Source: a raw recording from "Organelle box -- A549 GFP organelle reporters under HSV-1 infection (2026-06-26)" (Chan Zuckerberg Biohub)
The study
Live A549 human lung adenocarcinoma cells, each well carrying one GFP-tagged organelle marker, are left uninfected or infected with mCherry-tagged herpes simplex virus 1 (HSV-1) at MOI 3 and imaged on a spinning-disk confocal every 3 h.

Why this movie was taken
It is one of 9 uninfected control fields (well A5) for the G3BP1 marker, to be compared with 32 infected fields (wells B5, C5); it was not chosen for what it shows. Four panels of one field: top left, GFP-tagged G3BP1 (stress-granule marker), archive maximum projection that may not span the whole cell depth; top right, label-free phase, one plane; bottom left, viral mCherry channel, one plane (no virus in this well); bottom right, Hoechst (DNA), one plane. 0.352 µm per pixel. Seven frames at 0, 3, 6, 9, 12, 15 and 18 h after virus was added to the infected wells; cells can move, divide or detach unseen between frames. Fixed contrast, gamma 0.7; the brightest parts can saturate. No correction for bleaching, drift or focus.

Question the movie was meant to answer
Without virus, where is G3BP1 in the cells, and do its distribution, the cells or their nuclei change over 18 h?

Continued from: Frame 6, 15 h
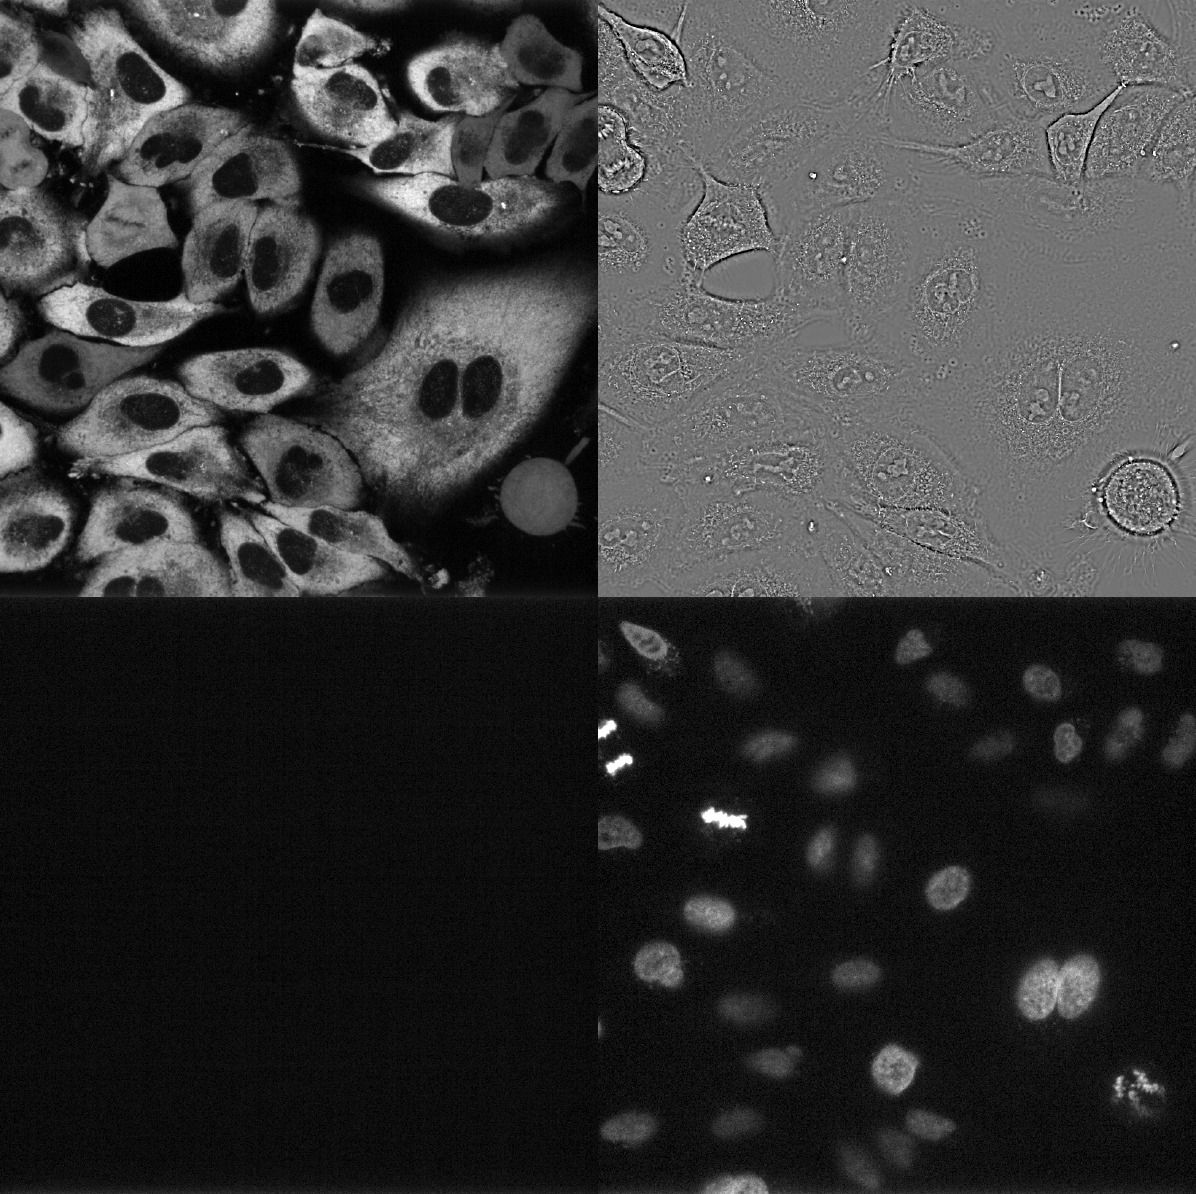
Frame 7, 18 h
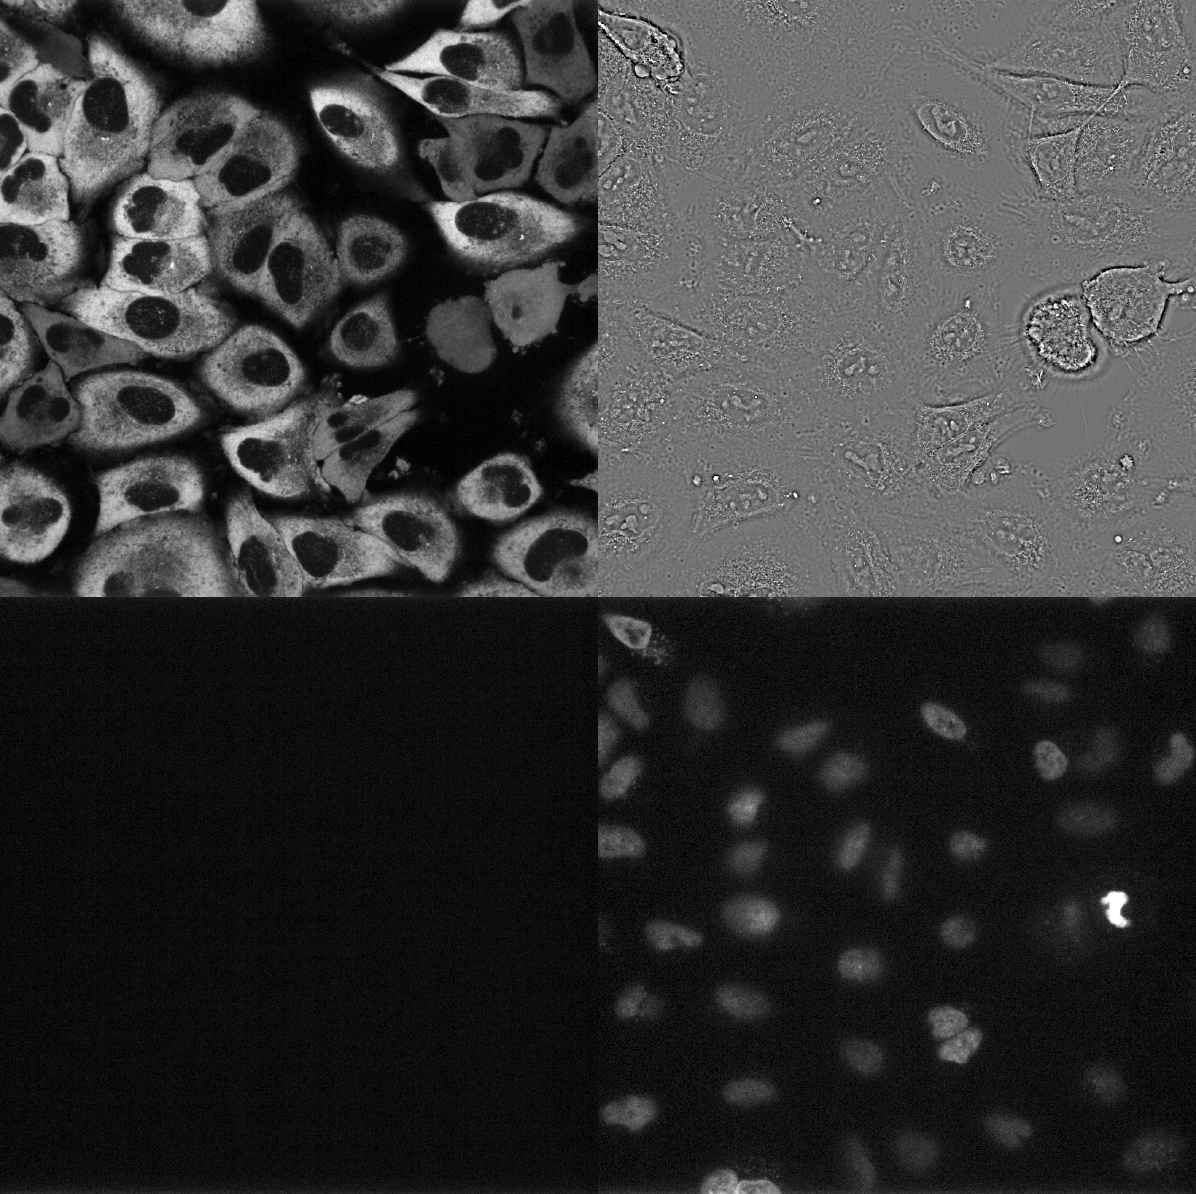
The cells complete divisions while G3BP1 stays dissolved. The plate-bearing cell has been replaced by two stacked daughters that exclude G3BP1 from lobed new nuclei and fill the gap beside them. One carries a dot again, so such dots can reappear after mitosis. Both wedge-shaped cells have probably divided too: two small round cells replace the upper one, and a narrow, dim pair replaces the lower one, whose low G3BP1 it shares. Each member of that pair has one nucleus in Hoechst; the two dark profiles in one of them are probably one nucleus crossed by cytoplasm.

The prometaphase cell is no longer rounded. Two spread cells with bright G3BP1 and bent or lobed nuclei of unequal size now lie about 10 and 20 µm from its centre. They are probably its daughters, although cells crawling in from the edge could also explain them. The binucleate cell has left its place; it may have crawled toward the edge or rounded up. Near there, two rounded, dim cells touch, and G3BP1 fills both without outlining an intact nucleus. One holds a compact, Hoechst-bright mass and the other shows only faint, out-of-focus DNA; this could be mitosis or death.

Over 18 h without virus, G3BP1 remained cytoplasmic in interphase, with sparse dots. Nuclear shape, mitotic DNA compaction and rounding all changed, so those alone cannot mark infection.

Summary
These uninfected A549 cells crawled, spread and divided for 18 h while G3BP1 stayed dissolved in their cytoplasm. From other work, G3BP1 condenses into stress granules when stalled translation releases mRNA (PMC10824102); no such widespread response appeared. At 0 h cells bordered open substrate, and some carried one or a few bright dots. By 3 h a spindle-shaped cell had spread; its nucleus looked less Hoechst-bright, but its outline hardly changed, so focus is the likelier cause than decompaction. Probable daughters appeared from 6 h, and two new pairs at 9 h had spread by 12 h. Division peaked between 12 and 15 h: at least four cells had probably become pairs and three more were in mitosis at 15 h. With their nuclear envelopes apparently broken down, G3BP1 filled the mitotic cells except around chromosomes. By 18 h the daughters of the plate-bearing cell excluded it again, so its usual location depends on the rebuilt envelope, and both wedge-shaped cells had probably divided. Division and probably immigration roughly doubled the visible nuclei, from about 20 to about 40, and filled much of the bare substrate. The four-lobed cell probably left two daughters; the fate of the binucleate cell and of two rounded cells at 18 h remained unresolved.

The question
Without virus, G3BP1 is diffuse in the cytoplasm and largely excluded from interphase nuclei, with sparse dots in some cells. The sampled frames show this clearly from 0 to 18 h. Its main redistribution is mitotic, shown at 15 h; faint nuclear signal in new daughters at 9 h may be overlying cytoplasm. Cells became more crowded, rounded and divided, and nuclei changed shape. Chromosomes condensed in mitosis, but Hoechst brightness in interphase nuclei follows the single focal plane too closely to report compaction. The movie therefore answers the question clearly for field-wide distribution, but only partly for short events: granules lasting less than 3 h could be missed. Dimness in rounded cells is not reliable evidence of lost G3BP1, because the projection may not span their depth. One field cannot give the frequency of these changes.

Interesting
1. The four-lobed cell entered mitosis by 15 h despite its abnormal nucleus, and two spread cells with lobed nuclei of unequal size lay around its place at 18 h. In other work, A549 cells made polyploid by a drug could resume division once it was removed (PMC6199859). Mitotic entry is fairly certain, the daughters are probable, and polyploidy, extra centrosomes or unequal segregation are guesses. Imaging every few minutes with centrosome and chromosome markers would test them.

2. A dot cluster at 12 h was absent from the probable same cell in metaphase at 15 h, and one daughter carried a dot at 18 h. Mitosis may dissolve and rebuild these structures, but identity and focus limit my confidence to low or moderate. Complete z-stacks with centrosome, P-body and poly(A) RNA labels, and endogenous G3BP1 staining, would test their nature.

3. A dim, phase-bright cell in the upper left corner, probably the same one throughout, has small Hoechst specks outside its nucleus from 0 h, in granular, vesicle-rich cytoplasm, and it blebbed at 9 and 12 h. That setting slightly favours dye or DNA in lysosomes over micronuclei. The specks are clear, their nature is not; DNA antibody, lamin and LAMP1 staining, with DNase controls, could separate these.

